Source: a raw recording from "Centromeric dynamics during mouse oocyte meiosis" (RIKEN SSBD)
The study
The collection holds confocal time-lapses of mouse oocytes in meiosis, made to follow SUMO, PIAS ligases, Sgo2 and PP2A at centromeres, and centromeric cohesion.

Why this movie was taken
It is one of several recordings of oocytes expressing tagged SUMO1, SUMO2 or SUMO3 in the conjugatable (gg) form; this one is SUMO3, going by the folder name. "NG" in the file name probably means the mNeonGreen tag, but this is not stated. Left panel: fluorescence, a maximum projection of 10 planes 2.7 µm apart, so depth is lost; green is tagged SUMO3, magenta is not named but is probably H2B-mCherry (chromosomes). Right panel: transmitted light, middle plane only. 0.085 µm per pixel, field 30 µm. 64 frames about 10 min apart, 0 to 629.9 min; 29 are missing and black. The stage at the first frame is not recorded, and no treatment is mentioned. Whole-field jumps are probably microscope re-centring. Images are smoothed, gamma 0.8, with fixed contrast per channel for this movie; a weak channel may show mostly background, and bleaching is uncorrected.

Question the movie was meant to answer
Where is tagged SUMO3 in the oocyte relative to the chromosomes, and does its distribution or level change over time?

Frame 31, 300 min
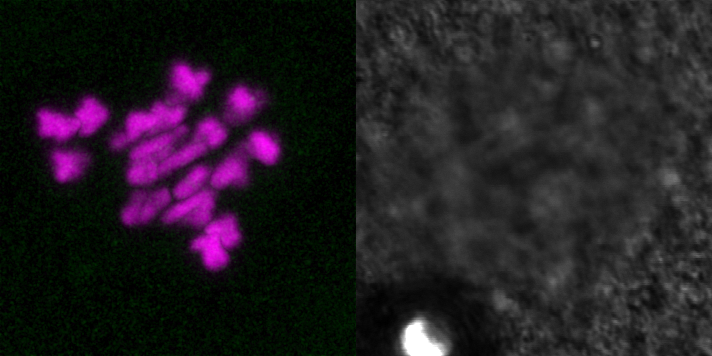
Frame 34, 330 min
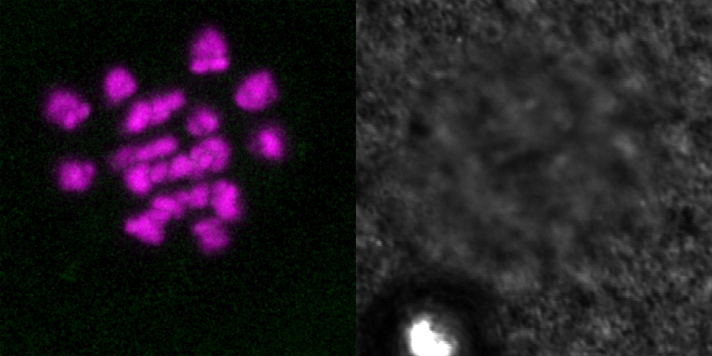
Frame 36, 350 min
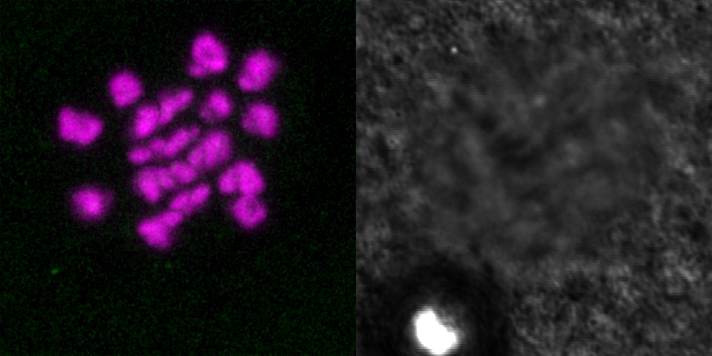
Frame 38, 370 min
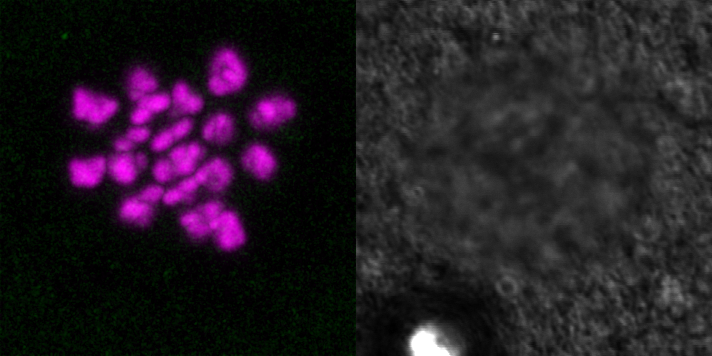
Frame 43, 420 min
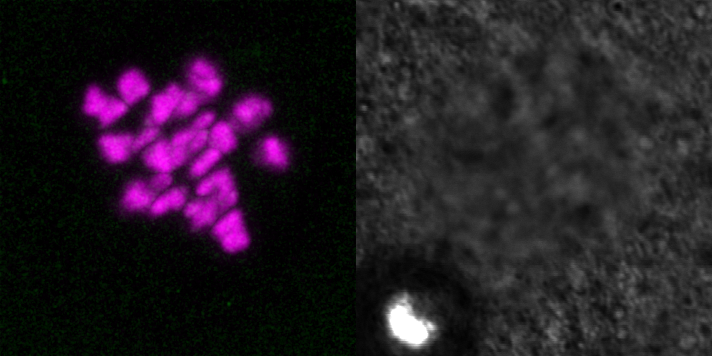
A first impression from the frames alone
Tagged SUMO3 leaves the bivalents in prometaphase I, then gradually re-accumulates along them over about 5 h. Seen: chromosomal SUMO3 is at its lowest, near background, at 170-300 min. It is faintly above that at 330 min, about double at 420-450 min and over four times at 600-630 min, while the probable H2B signal rises only about 30%. A constant bleed-through from the chromatin channel cannot explain this. Established: endogenous SUMO-2/3 is found on mouse oocyte chromosomes before and at metaphase I. Inference: either the balance between SUMO ligases and SENP proteases shifts toward conjugation on chromosomes, or chromosomal binding follows a growing tagged pool. The loss followed by recovery is the unusual part, because a single fixed time point would show only one state.

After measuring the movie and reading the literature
SUMO3 returns to chromosomes in some egg cells
In a maturing mouse egg cell, a tagged protein modifier called SUMO3 mostly leaves the chromosomes after the nucleus opens and then climbs back about five-fold over five hours while the chromosomes are still undivided; this slow return was seen in two of four SUMO3 egg cells, and its cause was not tested.

First, what is not established. The cause is untested: no non-conjugatable SUMO, E1 inhibitor, endogenous staining or unprojected stack was available. And the slow return is seen in 2 of 4 SUMO3 oocytes, not all.

When this oocyte's nucleus breaks down, tagged SUMO3 first stays on the chromosomes and in a few bright bodies, then fades. From about three hours the bivalents are barely brighter than their surroundings. The first reader said SUMO3 then returns along them, and the pixels confirm it. Chromosomal excess is 2.5-2.9 units for most of 170-300 min, 3.9 at 330, 5.4 at 420, 8.2 at 490 and about 13 at 600-620 min, against a null spread of 0.3-0.9. It comes as a step, a flat stretch, a climb and a plateau. The green pattern alone follows the bivalents.

Simple artefacts are unlikely. Chromatin signal rises about 30% while the green/magenta slope rises about five-fold; in sibling L24 chromatin is flat while SUMO3 more than doubles. Clipping of the dark end understates the rise; crowding in the projection cannot explain the late values, when chromatin area is larger. Nearby cytoplasm falls while chromosomes brighten at 300-490 min, so a growing pool does not explain the early part; after about 520 min both rise, so it may contribute. At the very end the slope falls back to 7.0% from 8.7%.

Siblings both help and hurt. L24 retreats to spots, then brightens over all bivalents from about 400 min, before apparent separation near 570 min, and is far brighter at 620 min. The one SUMO2 oocyte rises weakly from about 350 min and divides near 430 min, with a dip at 430. L19 shows no resolved rise before anaphase, and L25 none to 400 min, with frames then missing until after anaphase. Both are near the display floor. The one SUMO1 oocyte has a weak late rise.

The likeliest reading is that the return belongs to the approach to anaphase I, stretched here in an oocyte still undivided some ten hours after envelope breakdown. A delay effect or cell-to-cell difference is the main rival, given the two non-repeats.

The source paper could not be opened (a check has no text). From memory its theme is SUMO2/3 near centromeres after anaphase onset, and the file name suggests this series is displayed there. The nearest paper opened shows live SUMO leaving at envelope breakdown and gaining on worm chromatin by metaphase. Fixed mouse oocytes show SUMO-2/3 on chromosomes throughout, with no trough described in the passages read. What remains new is only the hours-long live recovery in two mouse oocytes.

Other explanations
(1) Delay or arrest effect, or cell-to-cell expression difference: about 25%. For: absent in 2 of 4 SUMO3 oocytes, both of which divide by about 460-470 min; the main oocyte never divides by 630 min. Against: L24 rises and then appears to divide, as does L13 weakly. (2) Binding follows a growing tagged pool: about 10% for the early rise, plausible for part of the late one. Against for 300-490 min: cytoplasm near the chromosomes falls more than two-fold while chromosomes gain 2.8-fold, and in L24 cytoplasm goes 4.2 to 1.9 as chromosomes go 4.5 to 10.9. For: after about 520 min both rise together in the main movie, and late cytoplasmic rises occur in siblings, inside the cell. Caveat: the ring may include bleaching autofluorescence and a clipped floor, so the free pool is not cleanly measured. (3) Bleed-through, depth or focus: about 4%. Magenta rises about 30% (flat in L24) and the green/magenta slope rises about five-fold; constant bleed-through is capped by the trough slope of about 1.5%. (4) Crowding in projection as the plate tightens: about 5%. Chromatin area falls about 17% from 300 to 490 min (17,709 to 14,749 px), which could add a little to that part, but it is 19,000-20,400 px at 570-630 min, when green is highest.

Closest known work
Nearest opened: PMC4268692, C. elegans embryos; mCherry-SUMO is released at envelope breakdown, rises on chromatin by metaphase, falls in anaphase. Same: live loss then gain before segregation. Differs: mitosis, minutes, opposite anaphase behaviour. Left as new: only that two mouse oocytes in meiosis I show a trough and an hours-long return of tagged SUMO3 over bivalents. Others: PMC6679583 (opened), live GFP::SUMO in C. elegans meiosis I, peaking in early anaphase between chromosomes; differs: ring/midzone. PMC6138424 (abstract only), conjugation/deconjugation balance on C. elegans ring complexes. PMC11496499 (opened), fixed mouse oocytes with endogenous SUMO-2/3 on chromosomes from envelope breakdown through pre-MI, MI, anaphase I and MII; this does not show a trough in the passages read and so speaks mildly against one for endogenous protein. PMC8206635 (opened), review citing Feitosa 2018 for SUMO2/3 at centromeric regions at MI and MII, a pattern that differs from whole-bivalent signal. PMC4616058 (opened), SENP3 declines at MI/MII by blot, but its knockdown lowers SUMO-2/3 conjugates. PMC9194678 (opened), SUMO with PML around mouse oocyte chromosomes, fixed. PMC8013787 (opened), no SUMO content in passages returned.

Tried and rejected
Wide (8-25 px) and thin (4-12 px) rings agree on the trend. After polar body formation the bright midbody and cell border enter the ring; negative values in L13 and L25 after about 540 min were discarded. Comparing levels between SUMO1, 2 and 3 was rejected because contrast is set per movie. L19 and L25 were not used as firm true negatives (near the display floor), though the same measure detects L19's early chromosomal signal (8.2 at 20 min) and its telophase signal is visible; they still count as non-repeats. SUMO1 L2 before 300 min is confused by moving bright spots. Not run, because not possible here: non-conjugatable SUMO, E1 inhibitor, endogenous staining, unprojected stacks.

